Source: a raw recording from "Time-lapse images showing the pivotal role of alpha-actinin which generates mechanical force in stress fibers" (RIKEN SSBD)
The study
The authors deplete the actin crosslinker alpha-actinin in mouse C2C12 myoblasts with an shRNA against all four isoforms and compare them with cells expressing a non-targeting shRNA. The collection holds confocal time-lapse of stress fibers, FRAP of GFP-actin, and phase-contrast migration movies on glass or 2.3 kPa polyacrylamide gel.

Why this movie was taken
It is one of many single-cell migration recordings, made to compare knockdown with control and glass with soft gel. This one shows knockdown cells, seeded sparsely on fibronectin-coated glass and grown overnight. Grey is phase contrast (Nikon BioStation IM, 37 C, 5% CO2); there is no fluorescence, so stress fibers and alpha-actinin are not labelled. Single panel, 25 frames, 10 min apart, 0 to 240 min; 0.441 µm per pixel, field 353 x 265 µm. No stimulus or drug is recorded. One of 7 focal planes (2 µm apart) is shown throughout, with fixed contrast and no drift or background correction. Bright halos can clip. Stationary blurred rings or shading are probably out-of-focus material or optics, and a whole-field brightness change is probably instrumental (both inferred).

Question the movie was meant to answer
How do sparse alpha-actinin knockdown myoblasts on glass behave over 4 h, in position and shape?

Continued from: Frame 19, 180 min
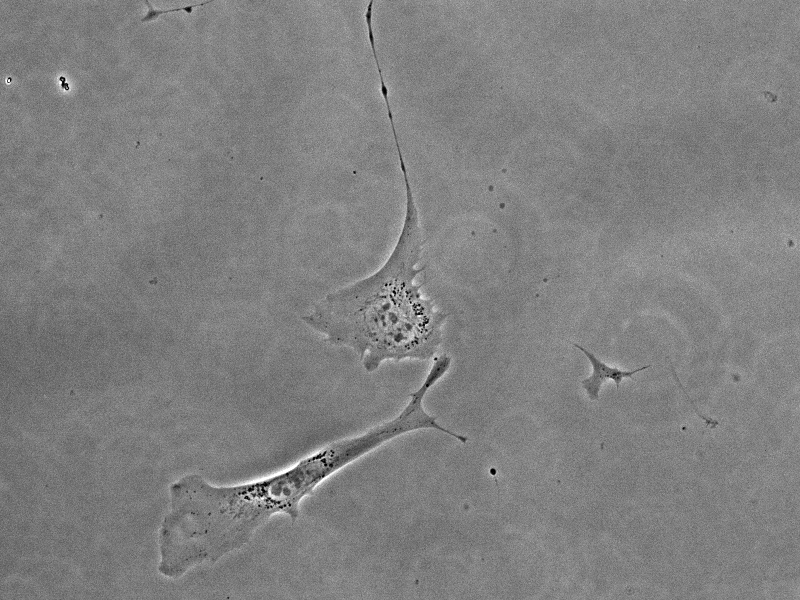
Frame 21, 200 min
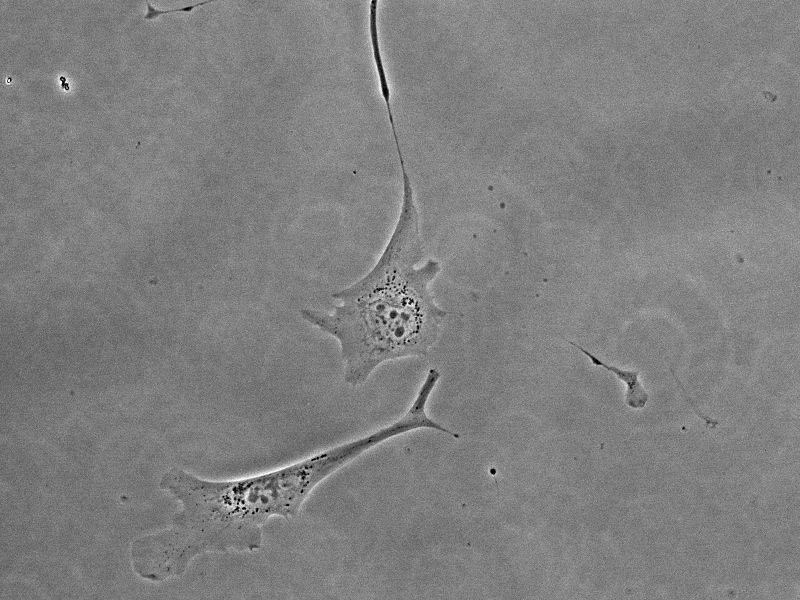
The lower daughter finally gives up its hold beside its sister, but its front splits as the rear releases. The tail tip slides about 8 µm and its bulb drains into a slim rod, leaving a gap of several micrometres. With no visible bridge, the daughters have probably completed abscission. The other tail tip slips only 3-4 µm. The nucleus advances about 7 then 4 µm, so slowing continues despite this release; the rear is not the only brake. Two lobes form on the fan: the lower one gains about 12 µm, while the upper stalls and turns angular. The body widens and absorbs the hook.

The upper daughter stays multipolar: its sister-facing lobe grows about 10 µm and a blunt arm replaces the flank spikes, but the nucleus hardly moves, weakening my suggestion of a turning axis. Its nucleoli look rounder, consistent with post-mitotic maturation. A thick column descends its beaded process, perhaps recoil from an unseen outer end, or material from another cell.

The isolated arm reverses, shifting its pad about 15 µm outward.

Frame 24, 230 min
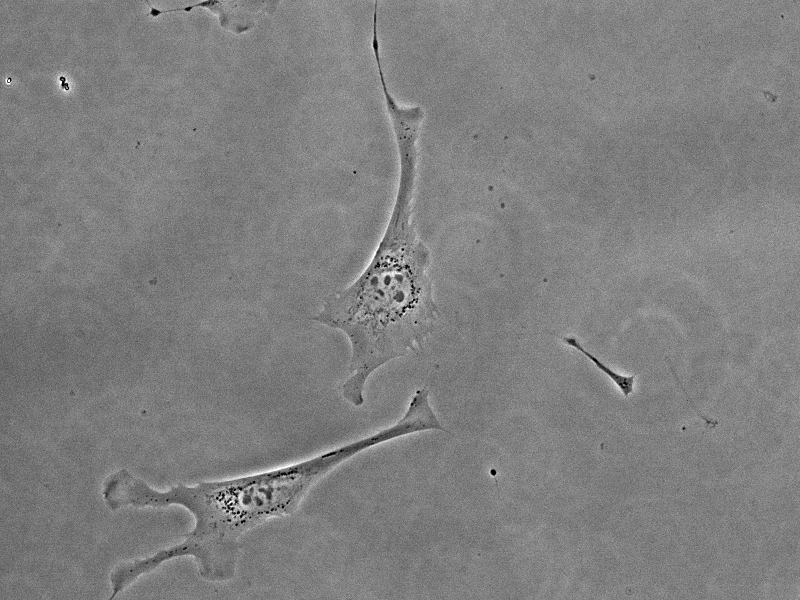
The lower daughter stops translocating because its front divides into competing arms. One lobe stretches past the field edge by 220 min and its fan then collapses to a point; the other gains about 25 µm overall but narrows to a stalk, and a third lobe appears by 230 min. Its nucleus stays put although both tail tips slip roughly 8-11 µm and the rear webs into a triangle. Divided traction, rather than rear grip alone, is therefore probably the limit.

The upper daughter instead lengthens along its process. The thick column slides about 30 µm to reach it by 210 min, and a lobe appears at the junction, then climbs 12-14 µm per step as the thread thins. The column may have delivered membrane and cytoplasm. The nucleus follows by about 12 µm, mostly after 220 min, which revives the turning axis I doubted at 200 min. The sister-facing lobe still lengthens, so polarity is incomplete. Another cell's lamella enters the field from 220 min, by 230 min roughly 50 µm from the process, so the sisters are not alone, though no contact is visible.

The isolated arm loses its pad and contracts into a rod with swollen ends.

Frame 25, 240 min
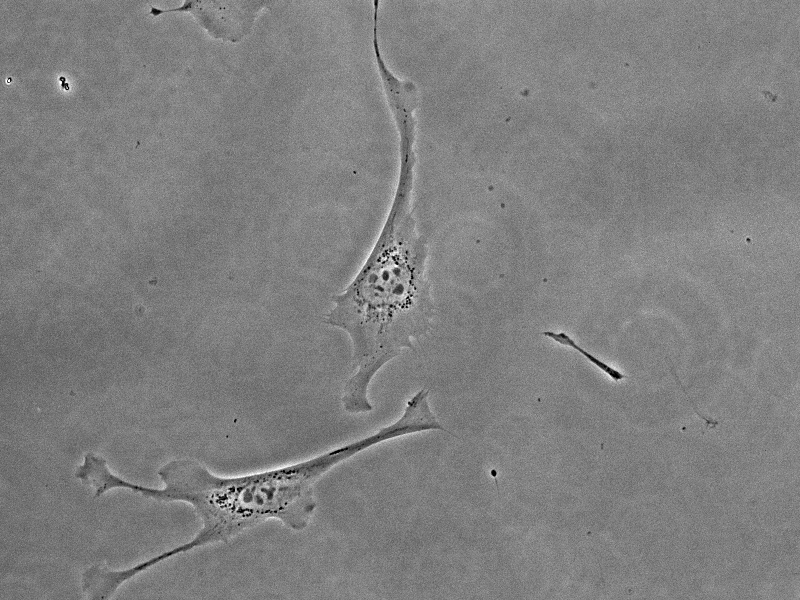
The lower daughter stays stalled because it keeps making new fronts instead of committing to one. Its nucleus holds still while the upper-left arm thins to a stalk and its tip gains roughly 12-15 µm. The arm that had collapsed to a point respreads a fan, so that collapse was reversible. The third lobe withdraws, but new lobes bulge from the stalk's base and beside the nucleus. Local actin assembly, probably Rac-driven, is therefore still vigorous; both tail tips hold.

The upper daughter's lobe climbs another 11 µm along the thread and its nucleus follows by only 2-3 µm. One side flank pulls in about 6 µm, leaving short spikes, while the sister-facing lobe blunts and gains about 3 µm, so two ends still compete.

The isolated arm moves bodyward, its inner end by about 10 µm and its outer by about 5 µm.

Over 4 h the cell divided, and the nuclei now lie about 110 µm apart, mostly through post-mitotic travel by the lower daughter. Without controls, neither the multipolarity nor the stalling can be assigned to alpha-actinin loss.

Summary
A migrating myoblast couples actin-driven protrusion, integrin adhesion and myosin contraction; it travels only when one front dominates and the rear lets go. From 0 to 60 min this cell exchanged local fronts among several anchored arms, while its nucleus stayed within a few micrometres. Its nucleoli faded at 70 min, it rounded incompletely at 80 min, reached apparent metaphase at 90 min and was in cytokinesis by 100 min, with some long processes still attached. The daughters respread unequally along them from 110 to 130 min. The lower daughter polarized behind one fan, and its nucleus moved up to 17-19 µm per 10 min, fastest around 160 min. It released its hold beside its sister by 200 min, and its nucleus then stalled as its front split. The upper daughter stayed multipolar, then lengthened along its inherited process after 210 min. An arm cut off by 120 min kept remodelling without a nucleus. Protrusion, furrowing and recoil therefore all continued despite the intended depletion.

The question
The movie answers this partly. Shape changed continually: the mother was multipolar (0-60 min), rounded and divided (80-100 min), and the daughters alternated between polarized and multipolar forms (130-240 min). Position changed little before division (0 and 90 min). Between 130 and 240 min the lower nucleus moved roughly 90 µm and the upper about 25 µm, ending about 110 µm apart (130, 170 and 240 min). One lineage that divides midway is not a clean sample of migration, since rounding, respreading and inherited arms all affect displacement. In a non-targeting recording from the same set, a cell also rounded with a long arm attached and divided; both daughters became multi-armed, and each nucleus moved only about 30 µm in the last 150 min. Several arms and incomplete rounding are therefore not peculiar to the knockdown, and one lineage of each kind cannot show a difference in travel. Alpha-actinin levels and stress fibres are invisible, so nothing here can be assigned to the knockdown.

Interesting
1. The cell divided along its retained anchors (90-100 min), as the non-targeting cell did along its retained arm. Retained adhesions may orient the spindle; in other cultured cells, edge retraction during rounding correlates with the spindle axis [PMC4910015]. I am confident of the alignment, but not of the cause. Laser-cutting one process before metaphase, or using patterned fibronectin, in control and knockdown cells would test it.

2. The right arm thinned to a faint thread at 100 min and had no visible link to the cell from 120 min, yet flattened, recoiled and moved for the remaining 120 min. It may carry self-sufficient actin, adhesion and energy machinery. Isolation is likely, though a submicroscopic thread is possible. A membrane dye with photobleaching would test continuity; LifeAct and myosin reporters would show what drives it.

3. The sisters differed in travel. The lower one inherited an arm that already carried a lamella, so inherited protrusions may set post-mitotic polarity; unequal alpha-actinin or chance could also explain it. Confidence is low. Scoring arms and daughter tracks across many divisions, with single-cell alpha-actinin staining afterward and arm ablation, would separate these.

